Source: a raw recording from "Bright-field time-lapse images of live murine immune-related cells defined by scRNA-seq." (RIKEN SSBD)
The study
The depositors filmed single live mouse cells in bright field, then isolated each with an automated cell picker and assigned its type by single-cell RNA sequencing. One set covers three cell lines (T cell, leukemia, hematopoietic progenitor); the other covers primary blood CD4+ T, CD8+ T and B cells.

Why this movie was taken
It is one of many recordings in a collection that pairs label-free movies with sequencing-defined cell types, and it was not chosen for any event. It shows one cell typed as the leukemia line; the three lines were imaged as a mixture (inferred from the file name). Greyscale transmitted light, Nikon Ti2-E inverted microscope, 20x objective, one focal plane, no reporter: brightness is optical contrast and depends on focus. 30 frames, 1 min apart, 0 to 29 min. Single panel, 32 x 32 µm, enlarged 4x (bicubic) from 100 x 100 px to 0.08 µm per pixel, with one fixed contrast; no frames dropped or averaged. The crop appears re-centred on the cell in each frame (inferred), so travel cannot be measured and nearby objects may shift. Any other cell in view is of unknown type. No treatment, stimulus or control is recorded; medium, temperature and substrate are unknown.

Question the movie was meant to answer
No specific question is stated for this movie; what can be seen of the cell's outline, size, internal texture and surroundings over 29 min, and does any of it change?

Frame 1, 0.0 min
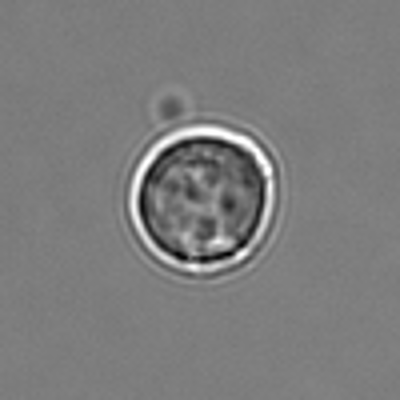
The subject is a single mouse leukemia cell, a blood-lineage cell that grows in suspension. Such a cell typically has a large nucleus with prominent nucleoli and a thin shell of cytoplasm holding mitochondria and vesicles. Beneath its membrane, an actomyosin cortex under tension pulls the unattached cell toward a sphere, while local changes in cortical grip or contraction can raise blebs, ruffles or protrusions. The recording follows the undisturbed cell for half an hour before picking and sequencing, so it probes spontaneous behaviour: cortical activity, volume and internal movement.

At the start the cell is rounded and about 10–11 µm across, with a continuous, sharply refracting edge and no tail, lamellipodium or large bleb, as expected of an intact, unpolarized cell. A slight corner on one flank may be a small cortical irregularity. The interior is mottled with dark patches 1–2 µm wide and a few bright spots near the margin; these could be nucleoli, chromatin clumps, mitochondria or vesicles, but without a label, and with contrast that depends on focus, I cannot assign them or trace a nuclear envelope. A small, defocused body lies just outside the cell, perhaps debris or a shed vesicle. No neighbouring cell is in view.

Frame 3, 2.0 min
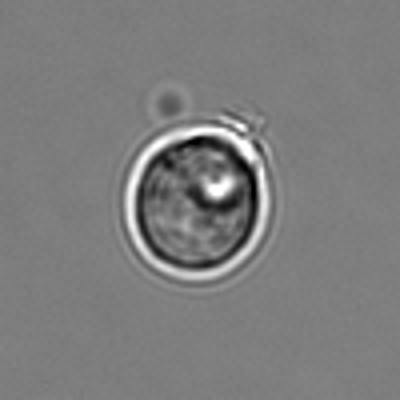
The leukemia cell has become active at one patch of its surface, the flank where the earlier slight corner sat. By 1 min that patch carries several fine, beaded projections about 1–2 µm long, and a very faint, rounded outline about 3 µm beyond the rim encloses them, as if a thin veil or a collapsing bleb covered the whole patch. By 2 min veil and beads have given way to a thin, ridge-like fold lying just off the edge, while the rest of the margin stays smooth. Rearrangement within a minute, confined to one patch, suits an actin-driven ruffle that spreads and folds back; the smooth, rounded outline keeps a bleb possible. The earlier corner may have been an early sign of this activity.

A strongly refracting body, roughly 2–3 µm across with a dark crescent, appears within the outline near this flank between 1 and 2 min. It may be a ruffle or bleb on the upper or lower surface seen through the cell, or a fluid-filled vacuole such as a macropinosome; one focal plane cannot separate these. The cell is also slightly elongated, but its outline remains intact and there is no sign of general blebbing.

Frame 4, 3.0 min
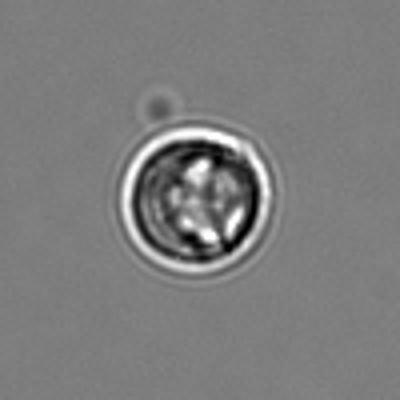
The leukemia cell has withdrawn or moved its lateral fold, and the cell is rounder again: its long axis is shorter by roughly 1 µm, leaving only a small notch in the rim at the formerly active flank. Cortical tension may have pulled the margin back toward a sphere.

Within the outline, the single refracting body is no longer recognizable. Several strongly refracting patches and bars, about 1–2.5 µm long, now lie across the middle and toward the opposite side. Such wholesale rearrangement in a minute is more easily explained by ruffles or small blebs on the upper or lower surface than by one stable vacuole, so the macropinosome reading is weaker. Alternatively, this unattached cell may have rolled, carrying its active patch from the side to the top or bottom. A changed cell height relative to the focal plane could add contrast, but the rim remains similarly sharp. The intact margin gives no sign of rupture.

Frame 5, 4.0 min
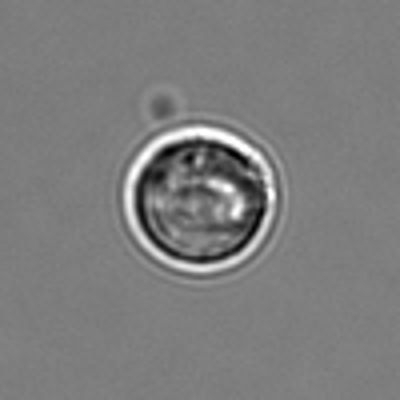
The leukemia cell keeps its surface activity on the same side, now spread over a longer stretch of margin. The single notch has become a ragged, finely beaded section of rim about 3–4 µm long, and the cell bulges slightly that way, by less than half a micrometre. Small actin-driven ruffles or microspikes, repeatedly built and withdrawn, would explain this. The smooth remainder of the rim suggests that the cortex there still holds the rounded shape.

The scattered, strongly refracting patches have given way to two bars forming an arc about 4 µm long, around a more evenly textured region. The arc could be a fold on the upper or lower surface, or organelles crowded along the nuclear edge; I cannot trace a complete nuclear boundary. This further rearrangement within a minute again argues against one stable vacuole. Rolling remains possible, but the persistence of the active margin on one side makes a large roll less likely as the sole cause.

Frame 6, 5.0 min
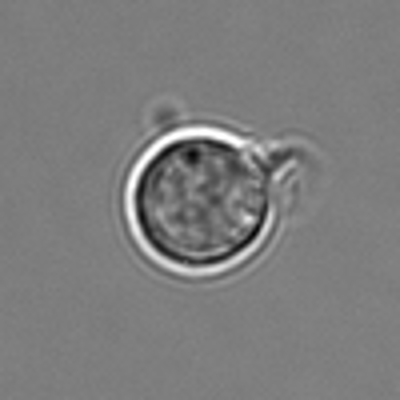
The leukemia cell has pushed a large, thin protrusion out of its active flank, reaching about 4–5 µm beyond the body within a minute. It is pale and faintly outlined, with streaks running outward from a broad base, as expected of a thin sheet with folds or ribs. This favours an actin-driven ruffle or lamellipodium-like veil over a smooth, rounded bleb, although a collapsing bleb remains possible. The rim loses its sharp edge only here, and the body keeps its size and roundness, so the protrusion has probably taken up little volume.

The refracting arc has vanished, leaving a finely mottled interior with one bright spot near the active side. Its loss as the sheet appears fits a surface fold that shifted to the margin, and weakens the idea of organelles lining the nucleus. A dark, roughly 1 µm granule near the margin seems to have kept its place, arguing against a large roll.

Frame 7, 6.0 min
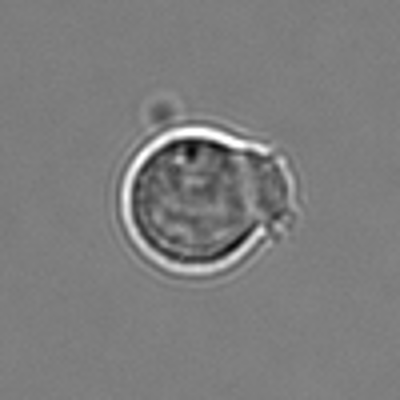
The leukemia cell has replaced the thin veil with a thicker, blunt protrusion on the same flank, so the active patch now deforms the body itself. The lobe is about 5 µm wide, extends roughly 2–3 µm beyond the former rounded margin, and has mottled contents much like the body's, suggesting that cytoplasm has moved into it. Cortical contraction may have pushed cytoplasm through a locally weakened cortex, as in a bleb, or actin growth may have widened the veil into a pseudopod. The uneven tip and small beaded projections at one corner favour some actin involvement, but one frame per minute cannot exclude a bleb that is already rebuilding its cortex.

A pale band crosses the lobe's base; it could be remnant cortex, a surface fold or the nuclear edge. The rest of the cell stays round and similar in width, and the dark granule keeps its place, so the cell is polarizing locally without an obvious roll.

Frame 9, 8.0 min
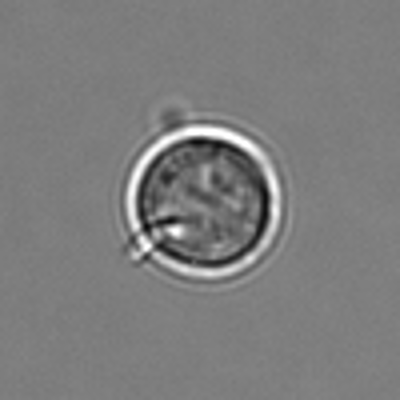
The leukemia cell has withdrawn its lobe and become round again, so the polarization was brief. By 7 min the lobe is narrower and tapered, its contents gathered into roughly 1 µm dark patches, with a fine thread trailing from its tip. By 8 min that flank is smooth and sharply refracting. Actomyosin contraction in the lobe could have driven cytoplasm back, leaving the thread as a retraction fibre or a fold of spare membrane.

At 8 min a small, beaded knob, extending 1–1.5 µm, sits on nearly the opposite side, beside a dark bar and bright spot within the outline. The cell has probably opened a new active site there: between 7 and 8 min the interior mottling matches best with a turn of only a few degrees, which argues against the old patch being carried nearly half-way round in the focal plane. The dark granule is no longer clear in its former place, so a tilt out of that plane or a focus change may still contribute. The inner bar probably marks a surface fold continuous with the knob, although a vacuole remains possible. The body does not shrink; its outline widens from about 10.3 to 10.7 µm between 6 and 8 min, which cytoplasm returning from the lobe, slight flattening or focus could explain.

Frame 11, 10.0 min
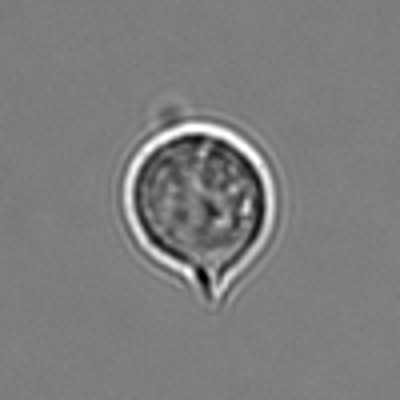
The leukemia cell drops the knob and, within two minutes, draws out a tapered point elsewhere, turning from round to teardrop-shaped. At 9 min only a bright streak inside the rim marks the knob's site, while a low corner rises almost opposite. By 10 min the corner is gone, and a point about 2–3 µm long stands roughly a quarter-turn away, on the arc between the two sites. Either the active patch is moving around the cortex or the cell is turning. From 8 to 9 min the interior mottling keeps its orientation to within a few degrees, which favours moving activity; from 9 to 10 min it changes too much to tell. The outside body cannot settle this, because its gap to the rim narrowed by more than 1 µm between 4 and 8 min, so it may not be attached to the cell.

The point's flanks curve inward, whereas cytoplasmic pressure would usually make a bleb bulge outward. It may instead be actin-supported, a gathered membrane fold, or a tail stretched from a local attachment. Its paler base lacks the body's coarse mottling, as if organelles were excluded. The body stays about 11 µm wide. With travel hidden by re-centring, I cannot call the point a front or a rear.

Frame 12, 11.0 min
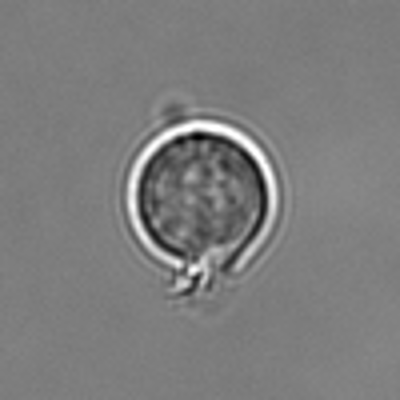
The leukemia cell has spread its point into a ruffling sheet at the same site, so the 10-min point was probably a gathered or early stage of the same protrusion. Curved folds now fan out 2–3 µm from a base about 4 µm wide, and a fainter veil reaches slightly farther. Several thin folds in place of one tip suit actin-driven ruffling, and make a passive tail stretched from an attachment less likely, though a collapsing bleb is still possible. A pale, finely textured wedge separates the sheet from the mottled body, again suggesting cytoplasm with few large organelles.

The refracting bar and bright spots inside the cell have disappeared, leaving even, fine mottling. The same pairing occurred at 5 min, which supports the idea that they were surface folds that shift to the margin or flatten, although focus or a small roll could contribute. The rim breaks only at the sheet's base, while the body keeps its width and internal contrast, arguing against rupture.

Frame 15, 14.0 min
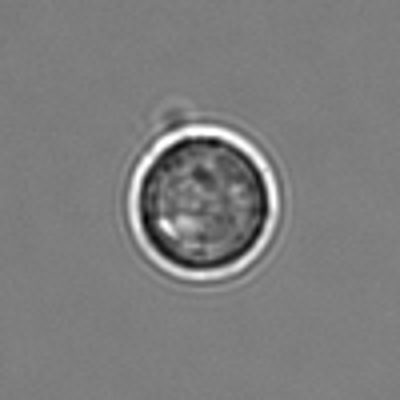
The leukemia cell takes in its ruffling sheet within a minute, then rounds up more slowly. At 12 min no sheet projects beyond the rim, but the body is egg-shaped, about 1 µm longer toward the former site, with a flattened flank beside it. By 14 min it is nearly spherical with a continuous rim. Local actin support has probably been lost, letting cortical tension restore the sphere. The body's width barely changes, so there is no sign of large volume loss.

As the sheet goes, strongly refracting spots return just inside the flattened flank. At 13 min they form bars along several micrometres of the margin, and by 14 min only one streak, about 1.5–2 µm long, and a paler patch remain, farther inside the outline. This reverses the 11-min exchange and supports folds moving between the margin and the upper or lower surface. A small roll could do the same, and newly enclosed macropinosomes remain possible, though no stable round vacuole is seen.

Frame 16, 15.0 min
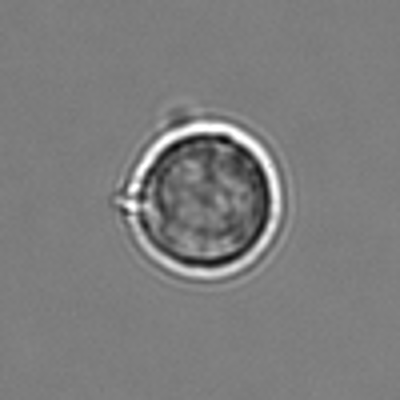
The leukemia cell has started another small protrusion after only about a minute as a near-sphere. A beaded spike, about 1–1.5 µm long, breaks the rim at one spot and the margin tapers slightly toward it, while the rest of the cortex stays smooth and the body keeps its width. Its narrow, uneven form suits a microspike or the edge of a ruffle better than a smooth, pressure-driven bleb, though a small collapsing bleb remains possible.

The bright streak inside the outline has vanished as the spike appears less than an eighth of a turn from its place. This again fits a fold shifting from the upper or lower surface to the margin, although a partial roll could swing it there. The dark patch near the middle is also lost, so a roll or focus change may contribute.

A dark arc and a pale crescent about 1 µm wide now lie inside the spike's base. The arc may be part of the nuclear edge with thin cytoplasm outside it, but I cannot follow it around.

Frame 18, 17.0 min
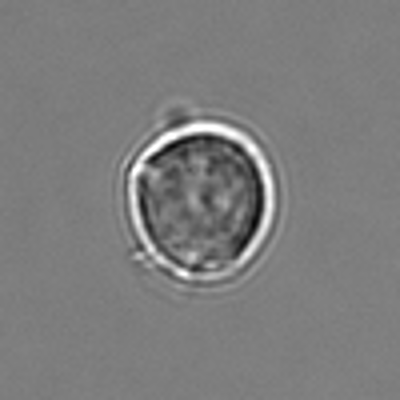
The leukemia cell takes in its spike, then becomes active at several parts of its surface at once. At 16 min its outline is almost circular, with only a faint tick on the rim, while strongly refracting spots and bars, about 1–2 µm across, lie inside the outline near nearly opposite margins. By 17 min most of these have gone, and the margin carries a beaded tuft about 1 µm long, a blunt corner on one side of it, and a shallow cap about 4 µm wide on the other.

This again fits surface folds shifting between the upper or lower surface and the margin, although focus or a roll may contribute. Several separated sites make rolling of one active patch insufficient as the sole explanation. The tuft suits small actin-driven microspikes or ruffles, whereas the smoother cap, lacking the dark inner rim and holding bright spots, could be a low bleb or a broad fold. The flattened flanks probably reflect uneven cortical tension. The rim stays continuous and the body is only slightly narrower, with no sign of rupture.

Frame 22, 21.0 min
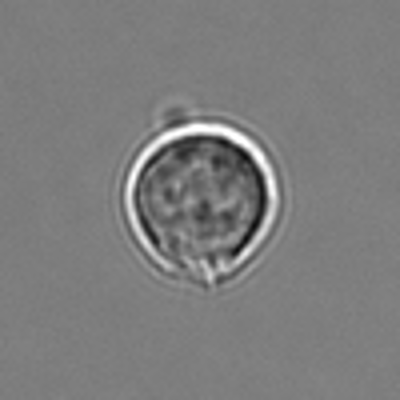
The leukemia cell gathers its scattered activity onto one flank, rebuilding protrusions there for several minutes. At 18 min the tuft, corner and cap are gone. The body tapers smoothly to a point near the cap's former place. Its unbroken, smooth edge and fine mottling suit a pressure-filled bulge, but the rim contrast there is only about a third of that elsewhere, so the taper is probably thinner than the body and an actin-supported wedge is as likely. Strongly refracting patches appear just inside the former corner, as if its folds had moved onto the upper or lower surface.

By 19 min the body is round again, with a beaded tuft and faint threads beside the former taper. At 20 min a pale veil about 4 µm wide interrupts the rim there, and by 21 min it has shrunk to short ribs and a small tip. This sequence suits a ruffle spreading and then folding back. The site shifts only slightly along the margin between 19 and 21 min, and from 20 to 21 min the interior mottling turns by only a few degrees, in the opposite direction within error or not at all. A lasting local actin bias is therefore more likely than a patch carried by rolling. The steady body width argues against large volume loss.

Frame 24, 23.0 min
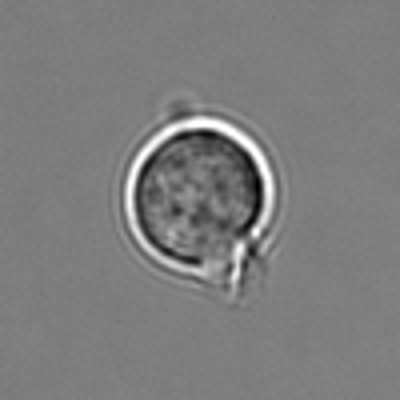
The leukemia cell keeps rebuilding its protrusion on the same flank, so the local actin bias has probably lasted at least four minutes. By 22 min the short ribs have opened into a thin, ribbed veil reaching about 3–4 µm beyond the body. By 23 min this has drawn into a steep, strongly refracting ridge about 4 µm long, with a pale wedge on one side and a fainter veil on the other. A sheet that spreads and then folds suits ruffling better than a smooth, pressure-filled bleb.

The ridge runs from inside the outline across the margin, the clearest sign yet that bright inner bars can be continuous with surface folds. However, at 22 min a bright spot about 1–1.5 µm wide lies inside while the veil is out, so the two need not simply swap. It is gone by 23 min, arguing against a lasting vacuole there.

The active site drifts less than a tenth of a turn, through local spread or a slight roll. The body's width holds.

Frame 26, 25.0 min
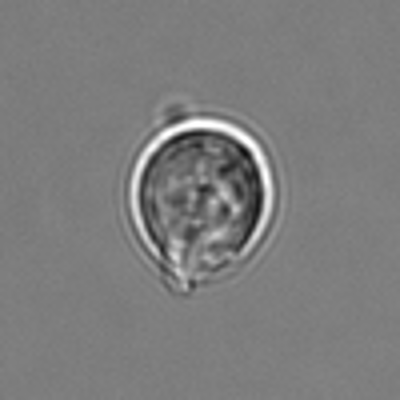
The leukemia cell gathers its ruffle into a narrow stalk, and its body now takes up the polarity, becoming pear-shaped at 24 min and egg-shaped at 25 min. The ridge first becomes a strongly refracting knot at the margin with a stalk about 2 µm long, beside a blunt corner. The straightened flanks suggest that the cortex is drawn toward this site, perhaps by contraction or by cytoplasm entering its base. A tail held by a local attachment is also possible.

By 25 min the stalk has shortened to a beaded tip. Bright folds run from it into the outline, beside a roughly 3–4 µm stretch of weak, uneven rim, so the ruffle has probably spread back across the upper or lower surface. Coarser contrast elsewhere inside could be more folds, shifted organelles or focus.

The tip drifts about a tenth of a turn. The outside body barely moves, but its earlier approach to the rim makes firm attachment doubtful, so it cannot tell whether the active site shifted along the cortex or the cell rolled slightly. The body narrows by about half a micrometre as it lengthens, which fits reshaping without clear volume loss.

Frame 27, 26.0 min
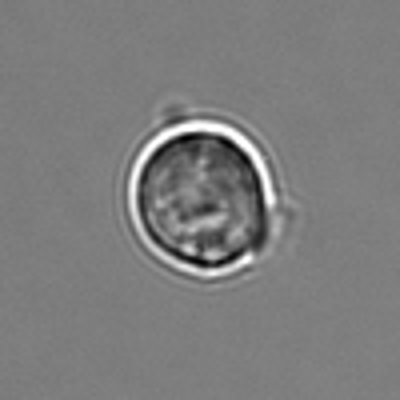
The leukemia cell has taken in its beaded tip and rounded up, while a new thin veil opens about a fifth of a turn along the margin. The rim has closed smoothly over the former tip, leaving only a faint corner, and cortical tension has probably shortened the body by about 1 µm. The veil interrupts the rim for 4–5 µm and reaches roughly 2 µm out, starting close to where the weak rim ended at 25 min. Actin activity has therefore probably spread sideways, although a partial roll could carry the patch there; the outside body has not moved, but it may not be attached, and the interior has changed too much to report a turn.

Behind the veil, the body keeps a sharp, flattened dark boundary, so little mottled cytoplasm has entered. That fits a thin ruffle; a clear bleb lifted off its cortex would look similar, but usually with a smoother, rounder edge.

Bright spots inside the former tip and a bar about 3 µm long may be its folds, now on the upper or lower surface.

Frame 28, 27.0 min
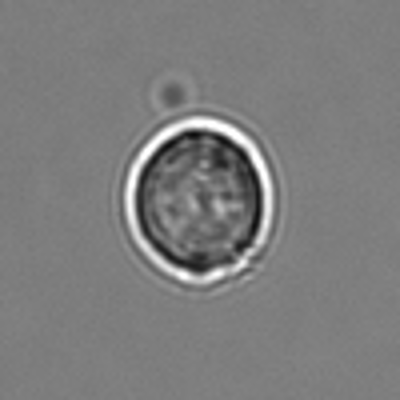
The leukemia cell has folded its veil back into a short, beaded stretch of margin, about 2 µm long, at the end of the veil's former base nearer the old tip. The rim has closed over the rest, where the body is rounded again. A thin sheet that withdraws within a minute and leaves small folds fits an actin ruffle better than a bleb, though a collapsing bleb could also leave a crumpled edge.

The faint corner at the old tip is now a blunt point, with a slightly hollow flank running to the beads. The body is nearly 1 µm longer along that axis at similar width, probably reflecting uneven cortical pull. The bright bar inside has given way to shorter patches near mid-cell, so its fold has flattened or moved, or focus has changed.

The small outside body now sits about 1.5 µm farther from the rim than a minute earlier, so it is probably not firmly attached to the cell.

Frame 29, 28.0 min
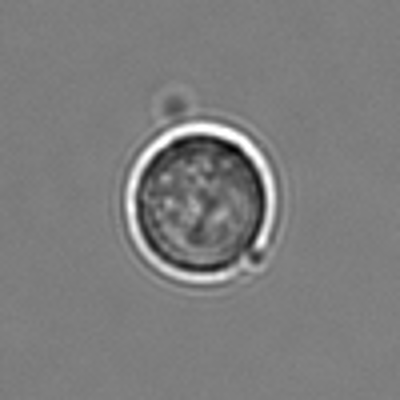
The leukemia cell has rounded up and gathered its beaded margin into one compact knob at the same site. The blunt point and hollow flank beside it are gone. The body is about 0.5 µm shorter along its former long axis and very slightly wider, so cortical tension has probably evened out the shape without clear volume loss.

The knob, about 1–1.5 µm across, has a dark centre and pale edge and interrupts an otherwise smooth rim. It is rounder than most of the earlier projections, so a small bleb is now a fair alternative to a ruffle folded up or seen end-on. A vesicle at the surface would look similar, but nothing is seen to detach.

The interior has shifted again to smaller, scattered bright spots. Surface folds may have flattened as the cell rounded, though organelle movement or focus could contribute. The outside body lies slightly nearer the rim again, consistent with loose or no attachment.

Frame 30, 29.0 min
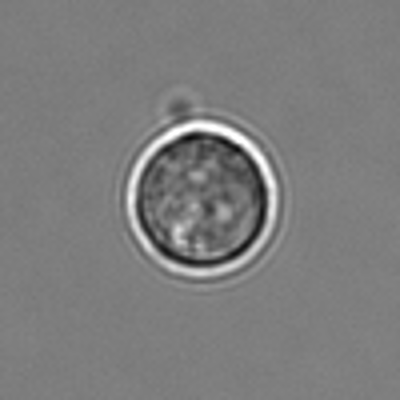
The leukemia cell takes in its knob and ends the recording almost spherical, its rim closed smoothly over the old site. Both a folded ruffle and a small bleb can be withdrawn within a minute, so the knob's identity stays open; no released vesicle is visible nearby, though one could be out of focus. A very blunt corner, less than half a micrometre high, now lies next to the outside body, perhaps uneven cortical tension or the start of another protrusion.

Strongly refracting patches, together about 2 µm long, appear inside the margin about a fifth of a turn from the knob's site. They could be folds on the upper or lower surface, but the interior mottling as a whole shows little or no turn since the previous minute, so the knob has probably not been carried there by a roll in the focal plane. New folds, organelles or focus remain possible.

Across 29 min, the cell repeatedly built and withdrew protrusions while its body stayed near 10–11 µm wide and its rim intact. This suggests a living cell with an active cortex, without lasting polarity, division or clear volume change.

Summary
The leukemia cell behaves as a tense sphere with a restless surface. Cortical tension probably keeps it round, while local actin assembly, and perhaps occasional cortical weakening, raises protrusions that tension pulls back. This is inferred from shape, since actin and myosin are unlabelled.

The cell starts rounded (0 min). One flank forms fine projections under a faint, rounded veil (1 min), folds (2–4 min), a larger thin veil (5 min) and a blunt, mottled lobe (6 min), withdrawn by 8 min as a knob appears nearly opposite. The cell then draws out a point (10 min), spreads it into a ruffling sheet (11 min) and rounds up by 14 min. After a spike (15 min), several sites become active (17 min). Activity then stays largely on one flank: veils and ridges form (20–23 min), the body becomes pear- then egg-shaped (24–25 min), and another veil folds back (26–27 min). A last knob disappears between 28 and 29 min, leaving a near-sphere.

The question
The movie answers partly. Outline change is clear: compare the round cell at 0, 14 and 29 min with the lobe at 6 min and the egg shape at 25 min. The body stays roughly 10–11 µm wide, but its outline is about half a micrometre wider at 29 min (10.7 µm) than at 0 min (10.2 µm). Most of that rise comes between 6 and 8 min, as the lobe is withdrawn; afterwards the width fluctuates between about 10.3 and 10.8 µm. Swelling, flattening, retrieved protrusions or focus could explain it, so small volume changes remain unresolved. Internal texture changes repeatedly, but folds above or below the cell, organelles and focus cannot be separated. Only a small outside body lies nearby; its gap to the rim changes by up to about 1.5 µm in a minute, so it is probably not firmly attached, and its identity is unknown. No division or rupture is seen. Travel cannot be measured.

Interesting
1. Bright bars inside the outline often fade as protrusions appear at the margin (4–5, 10–11, 14–15 min), and one ridge crosses the rim at 23 min. Folds may move around the surface as a membrane reserve; folding and unfolding of excess surface has been proposed to drive shape change in other rounded cells (PMC4807848). Low to moderate confidence: over the whole movie the inverse relation is weak (rank correlation about −0.4, similar in a second leukemia cell), and at 22 min both coexist. Fast three-dimensional imaging of labelled membrane would test this against rolling.

2. The cell may use two protrusion types: thin, ribbed veils (5, 22 min) and the thick, mottled lobe (6 min). The lobe could be a bleb or an actin-driven pseudopod. Low to moderate confidence. In primary T cells, lowering Arp3 disrupts lamellipodia and leaves balloon-like blebs (PMC7028084), so imaging actin and membrane every second, with Arp2/3 or myosin inhibition, would help distinguish them.

3. The active site moves, yet persists on one flank for several minutes (about 19–25 min). This could be a wandering polarity signal that never stabilizes without a cue or attachment. The interior mottling turns by only a few degrees between 7 and 9 min, while activity jumps to nearly the opposite side, so rolling in the focal plane is unlikely there. Confidence is still low to moderate, because the interior changes too much at other times to exclude rolling and the cell's attachment is unknown. Surface beads would report rotation, a Rac-activity reporter would follow signalling, and adhesive substrates or chemokine would test stabilization.

